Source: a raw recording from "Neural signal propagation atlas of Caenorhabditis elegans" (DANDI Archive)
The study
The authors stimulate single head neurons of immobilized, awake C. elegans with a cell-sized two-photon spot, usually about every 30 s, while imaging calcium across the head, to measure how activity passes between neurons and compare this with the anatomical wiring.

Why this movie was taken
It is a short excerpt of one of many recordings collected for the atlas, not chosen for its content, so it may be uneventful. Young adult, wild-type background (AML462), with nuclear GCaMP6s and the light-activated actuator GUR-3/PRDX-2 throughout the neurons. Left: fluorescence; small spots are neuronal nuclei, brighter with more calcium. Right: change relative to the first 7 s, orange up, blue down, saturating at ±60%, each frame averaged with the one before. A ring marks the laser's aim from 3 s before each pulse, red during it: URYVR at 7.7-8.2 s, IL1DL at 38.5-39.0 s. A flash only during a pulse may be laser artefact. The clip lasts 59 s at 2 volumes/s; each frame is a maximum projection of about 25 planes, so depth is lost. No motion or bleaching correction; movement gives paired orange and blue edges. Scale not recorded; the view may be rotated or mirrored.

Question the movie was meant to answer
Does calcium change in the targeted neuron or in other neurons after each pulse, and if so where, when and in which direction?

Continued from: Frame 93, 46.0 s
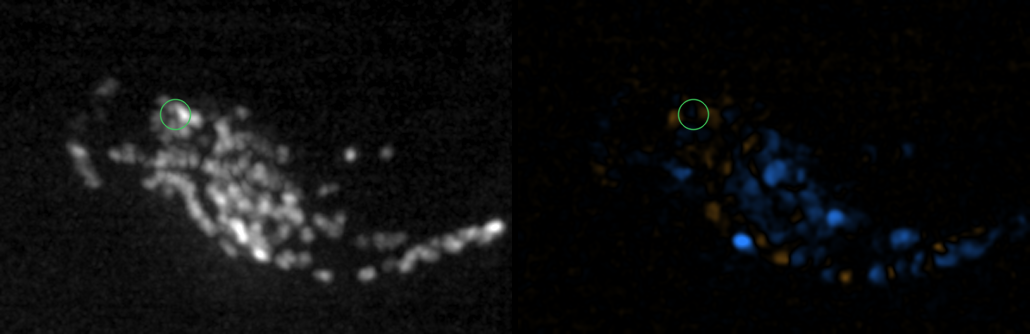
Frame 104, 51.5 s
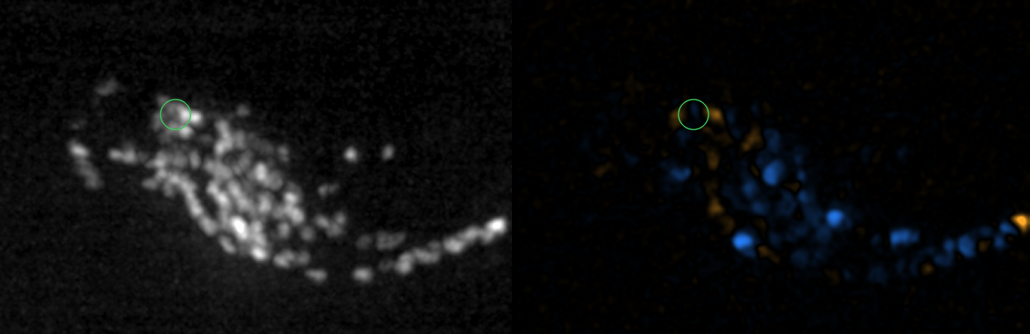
IL1DL's probable calcium rise is fading slowly: its nucleus lies about 15% above the pre-pulse level through 46.5-51.5 s, more than 12 s after the pulse, a decay compatible with nuclear GCaMP6s. The neuron just noseward of URYVR reaches its early level again by about 50 s. It rose within several seconds of both pulses, so it is a candidate downstream cell, but two events cannot exclude spontaneous activity.

The worm keeps making small movements, probably as body-wall muscle contracts and relaxes. Nuclei at the start of the cord stay displaced tailward until about 48 s, then step headward: their gains switch to the headward edges by 49.0 s and largely fade by 50.5 s. The cord's far nucleus follows a different course, gaining by 48.0 s, weakening by 50.5 s and gaining strongly again at 51.5 s. The two ends are therefore not moving together, so the tissue is being stretched and compressed locally.

The nucleus beside the start of the cord keeps its loss while its neighbours reverse direction, which makes lateral displacement unlikely. The ventral, posterior and middle-ganglion nuclei also stay low. The nucleus on IL1DL's tailward flank gains gradually, a trend that began before the pulse.

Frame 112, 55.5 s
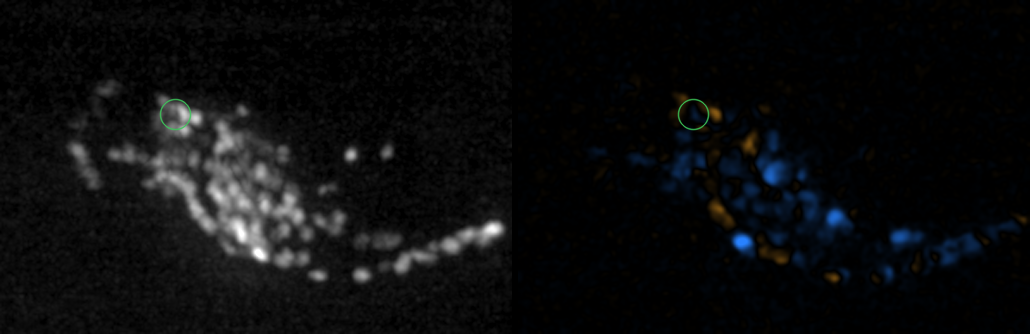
IL1DL's probable response is nearly spent: more than 16 s after the pulse its nucleus fluctuates, with a brief brighter spell near 54.5 s, and is back at its pre-pulse level at 55.5 s. The nucleus on its tailward flank now holds a gain throughout, but this built up from before the pulse, so slow calcium change or a lasting shift is likelier than a signal from IL1DL.

The worm's muscles keep nudging the tissue. The cord's far nucleus loses its gain by 53.0 s, regains it by 55.0 s and loses it again at 55.5 s, too quickly for nuclear GCaMP6s to be following calcium. The low ventral neuron's neighbours also fluctuate, strong at 53.0 s, weaker near 54-55 s and strong again at 55.5 s, but the farther noseward one stays above its early level on average. Movement may explain the fluctuation, while a sustained calcium rise could lie beneath it.

The ventral and posterior ganglion neurons and the nucleus beside the cord's start remain low. The middle-ganglion nucleus also stays low, but its loss varies with movement, so displacement probably contributes there.

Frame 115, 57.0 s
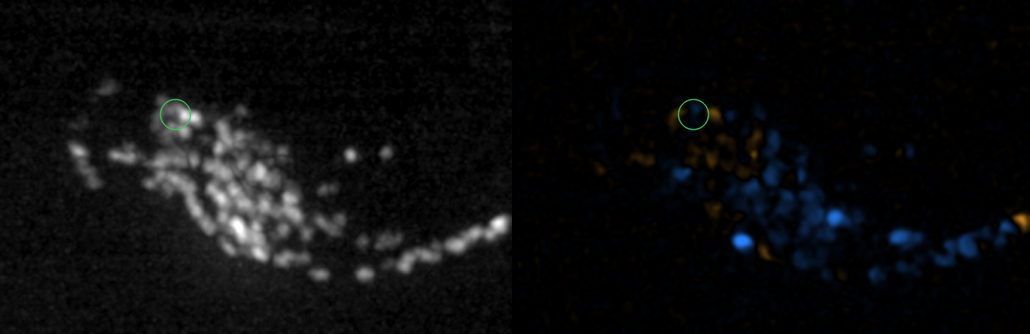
The worm's head tissue shifts again, probably through body-wall muscle, and this explains the changes better than neuronal signalling. The low ventral neuron's neighbours lose most of their gain by 56.5 s, leaving a thin edge on the tailward side, while the cord's far nucleus regains a strong gain only at 57.0 s, so the two regions do not move in step.

Several nuclei between IL1DL and the middle ganglia, and some toward the nose, move from loss or baseline to weak gain by 56.5 s and hold it. A slow shared calcium rise is possible, but the abrupt change across many cells, about 17 s after the pulse and alongside movement, favours a shift in position or depth. The middle-ganglion nucleus loses much of its dimming at the same time, which makes it less likely to be another quieter neuron.

The ventral and posterior neurons and the nucleus beside the cord's start stay low throughout, still suggesting sustained lower calcium. IL1DL's nucleus hovers just above its pre-pulse level, its probable response almost over.

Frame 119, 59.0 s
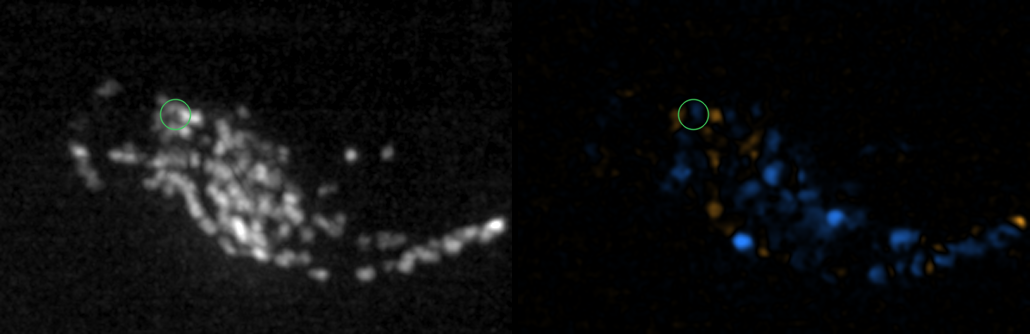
IL1DL's probable calcium rise has run its course: about 20 s after the pulse its nucleus is back at its pre-pulse level, slightly below its early mean. A prompt rise and a decline over many seconds fit a modest depolarization of the target or a cell beside it.

The head tissue partly moves back, so the shared gain between IL1DL and the middle ganglia now looks like displacement rather than a slow calcium rise. Gains there and toward the nose break up between 57.5 and 58.0 s, leaving only patches, while the middle-ganglion nucleus dims again. By 59.0 s thin tailward edges line nuclei at the cord's start, so body-wall muscle is probably still shifting the tissue.

The ventral and posterior ganglion neurons and the nucleus beside the cord's start end 55-65% below their early signal, against about 10% for a typical nucleus, so reduced calcium is likelier than bleaching; a lasting depth shift cannot be excluded.

Both targets therefore show modest probable responses. Only the neuron noseward of URYVR rose after each pulse, and with one trial per target the excerpt cannot show that this was evoked.

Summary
Head neurons signal through synapses, gap junctions and neuropeptides. Nuclear GCaMP6s reports their calcium slowly, while GUR-3/PRDX-2 should let the laser depolarize one chosen cell. URYVR flashed during its pulse (8.0 s), mostly with laser light, but its nucleus then held about 30% above its earlier level at 8.5-9.5 s and about 10% until 16 s. At IL1DL's aim, one nucleus at the tailward edge brightened at 39.0 s, stayed about 25% above its pre-pulse level to 44.5 s after the glow had gone, and returned to it by 58 s.

A neuron just noseward of URYVR brightened from about 13 s, peaked near 45% at 17-19.5 s, fell to a third below its early level by 33-41 s, and recovered from 42 s. A ventral-ganglion nucleus dimmed progressively from about 5.5 s and a posterior one over much the same period, each reaching half of its fall by 11-14 s; a nucleus beside the cord's start followed more slowly. They ended 55-65% down, against about 10% for a typical nucleus, suggesting reduced calcium beyond shared bleaching. The tissue jerked repeatedly for about a second at a time, probably through body-wall muscle, mostly where the cord leaves the head.

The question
The movie gives a probable yes for the targets. At each pulse, the aimed site held the largest or nearly the largest increase in the head, and it outlasted the laser. The IL1DL response is the clearer: it exceeds any earlier step in that nucleus, without displacement or defocus. The aim is slightly off that nucleus, so a close neighbour could be responding. URYVR's response is smaller and less certain. Both are modest; in another animal of this dataset, two targets climbed to about double or more within several seconds. Downstream effects are unproven. The neuron noseward of URYVR rose about 4-5 s after both pulses, but spontaneous activity could do the same. The ventral and posterior falls began before or around URYVR's pulse and are not attributable to it. The gains flanking IL1DL began before its pulse. Small responses could be hidden by laser light, motion or overlapping nuclei, so silent cells need not be unconnected.

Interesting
1. IL1DL's site rose within a second and faded over more than 10 s. The laser may have depolarized the cell briefly while calcium cleared slowly. Confidence in the rise is fairly high, in the cell's identity moderate; a laser-induced change in the indicator is possible. Repeat the pulse with actuator-free controls, aiming at each neighbour in turn and identifying them with NeuroPAL.

2. The neuron noseward of URYVR rose slowly after both pulses. It may receive delayed input, perhaps peptidergic, from several sensory neurons, or be spontaneously active. Confidence in a calcium change is moderate, in a link to the pulses low. Compare many trials with sham pulses.

3. Three neurons sank by more than half over 20-35 s with overlapping time courses. They may share a change of network state. Confidence is moderate; a depth shift could contribute. Track them in three dimensions against a calcium-insensitive red nuclear marker.

